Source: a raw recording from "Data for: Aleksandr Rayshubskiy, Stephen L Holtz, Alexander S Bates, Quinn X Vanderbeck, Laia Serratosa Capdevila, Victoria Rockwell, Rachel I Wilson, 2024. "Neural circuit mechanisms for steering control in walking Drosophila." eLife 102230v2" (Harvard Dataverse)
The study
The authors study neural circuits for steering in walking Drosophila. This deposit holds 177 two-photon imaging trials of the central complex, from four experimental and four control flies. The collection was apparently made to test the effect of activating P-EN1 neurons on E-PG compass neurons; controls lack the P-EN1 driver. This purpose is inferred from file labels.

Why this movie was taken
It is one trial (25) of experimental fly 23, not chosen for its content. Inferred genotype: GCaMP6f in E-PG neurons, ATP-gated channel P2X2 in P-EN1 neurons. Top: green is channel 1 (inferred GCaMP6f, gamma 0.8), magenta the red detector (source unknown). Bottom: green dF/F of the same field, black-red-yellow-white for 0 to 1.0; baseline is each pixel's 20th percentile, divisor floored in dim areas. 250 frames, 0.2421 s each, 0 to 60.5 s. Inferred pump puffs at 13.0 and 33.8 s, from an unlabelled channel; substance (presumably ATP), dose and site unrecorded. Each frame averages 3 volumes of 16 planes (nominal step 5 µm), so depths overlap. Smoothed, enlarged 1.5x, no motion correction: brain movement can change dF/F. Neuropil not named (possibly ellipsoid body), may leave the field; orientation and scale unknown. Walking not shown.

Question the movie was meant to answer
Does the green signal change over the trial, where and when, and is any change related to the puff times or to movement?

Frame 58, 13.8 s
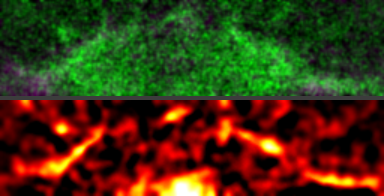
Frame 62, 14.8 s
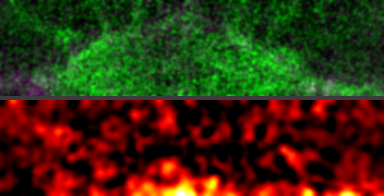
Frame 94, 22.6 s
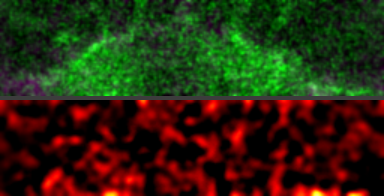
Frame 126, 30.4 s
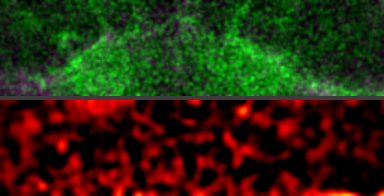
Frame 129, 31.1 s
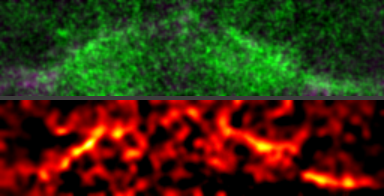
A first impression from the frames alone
E-PG calcium appears in the same narrow place about half a second after each puff. Frames: a compact, near-saturated dF/F patch stands at the lower edge of the dim middle at 13.6 to 13.8 s and again at 34.5 s. It has nearly the same position and width both times, and is absent in the sampled frames before either puff, including high and low brain positions (3.9, 6.8, 11.4, 31.1 s). The second patch arose while the brain was still. Established: P2X2 is ATP-gated, and P-EN1 cells excite E-PG cells with an angular offset. Inference: the puff recruits a fixed sector, perhaps where ATP reaches most P-EN1 arbors, and does not simply nudge the bump from wherever it was. Earlier notes report the same patch after most puffs in two other trials of this fly and none in its puff-free trial. The patch is cut by the field and lies in dim tissue, where dF/F is exaggerated.

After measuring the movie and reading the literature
Each puff moves compass activity to one place
In one fly, 8 of 11 drug puffs were followed within about a second by clear compass-cell activity at the same narrow spot in the brain, an effect the source paper already describes.

Not tested, because the data are not here: moving the puff site, saline puffs, single planes, the other three control flies, and walking. One test came out uninformative: all clear starting bumps in fly 23 lay at one place, so a fixed landing site cannot be separated from a fixed displacement. 

E-PG neurons carry one bump of calcium activity around the ellipsoid body, the fly's sense of heading, and P-EN1 cells shift it during turns. In this trial two puffs were given, and 2 of 2 were followed by activity at the lower edge of the dim middle. 

It is real. Uncorrected fluorescence doubles, from 0.18 to 0.40-0.42, and no other time exceeds 5 SD. Onset is 0.56 and 0.58 s after the puffs. The brain jerks at the first puff but barely moves at the second. Random times give 0 of 198 such rises. 

It repeats, though not every time. Across three trials of this fly 8 of 11 puffs pass a fixed threshold, against 0 of 745 random times, and the unrestricted largest rise falls at x 171-190 in 11 of 11. The three failures (one in trial 19, two in trial 22) are weak rises at the same place. A second experimental fly gives 4 of 4 at its own site. One control trial gives 1 of 8, which is no more than chance, and injected pulses would have been detected. In trial 19 the right-lobe activity falls as the central patch appears, and rises there again within 6 s after 4 of 5 puffs. 

Display and averaging cannot explain it: raw fluorescence shows it, and the percentile baseline only inflates its size in dim tissue. Averaging depths and three volumes blurs position and timing (0.24 s frames), and the field edge hides the full shape, so neither true centre nor size is known. Red is flat in the main movie on average (+0.1 SD) but rises 1-1.8 SD after 8 of 13 puffs elsewhere, so channel crosstalk may add to those responses. 

Time-locking and place are thus seen in two experimental flies. The cause is taken from the paper (PMC12279373): ATP in the protocerebral bridge near glomerulus 4, and "the bump tended to jump to the same location in every trial", which the authors used when timing puffs by hand. They report that jumps rarely follow puffs in controls. That the sector is set by which P-EN1 cells ATP reaches stays an inference. 

This is a rediscovery of an effect written in the source Methods. What is left as new is only per-puff counts and positions.

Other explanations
Fixed displacement from a fixed starting bump: about 5%. Not excluded by fly 23 pixels; the authors say they used the constant landing site to get large jumps, which argues against it. 
Motion or focus: about 1%. Second patch arose with little movement, first lasts into still frames, raw signal doubles. 
Dye bleed-through: about 1% for the main movie (raw red +0.1 SD). Elsewhere red rises 1-1.8 SD after 8 of 13 puffs (3 of 5 in trial 19, 1 of 4 in trial 22, 4 of 4 in fly 19), and follows green in fly 19 (r 0.57), so some crosstalk between channels in either direction is likely there. 
Coincidental bump movement: under 1%; bumps do move spontaneously, but shuffles and random-time rates reject it. 
Pressure, or ATP acting without P-EN1 P2X2: one control trial here gives 1 of 8, at or below chance; the paper reports rare jumps in four control flies. No saline puff was tested.

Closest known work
PMC12279373 (source, opened): same preparation, event and same-location remark. Left as new: nothing in kind, only per-puff counts and positions for two flies. 
Green et al. 2019, cited there for P-EN1 P2X2 stimulation and bump jumps: not read; two ids guessed from memory for the Green papers were not in the open collection. 
PMC10881397 (opened, passages): ATP/P2X2 in the bridge but in PFL2 cells, reading behaviour. 
PMC10881393 (opened, search words only): no P2X2 passage found. 
PMC5440168 (not opened, abstract opening only): turn-tuned neurons updating the compass.

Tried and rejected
My first count (5 of 5 and 3 of 4) was too generous: by the fixed criterion it is 4 of 5 and 2 of 4. My first peak search was confined to x 140-225 and so favoured the claim; the unrestricted search gave the same place. My first control p (0.78) used one region chosen after seeing the kymograph; the place-agnostic test gave 0.83 and passed an injection test. Trial 22's 25.0 s puff is very wide (79 px) with red +1.7 SD, so it may be a larger dose, movement or crosstalk. First registration and statistics scripts failed on code errors. Cannot be run here: moving the puff site, saline puffs, plane-by-plane data, control flies 02-04, starting bumps at varied places, walking.

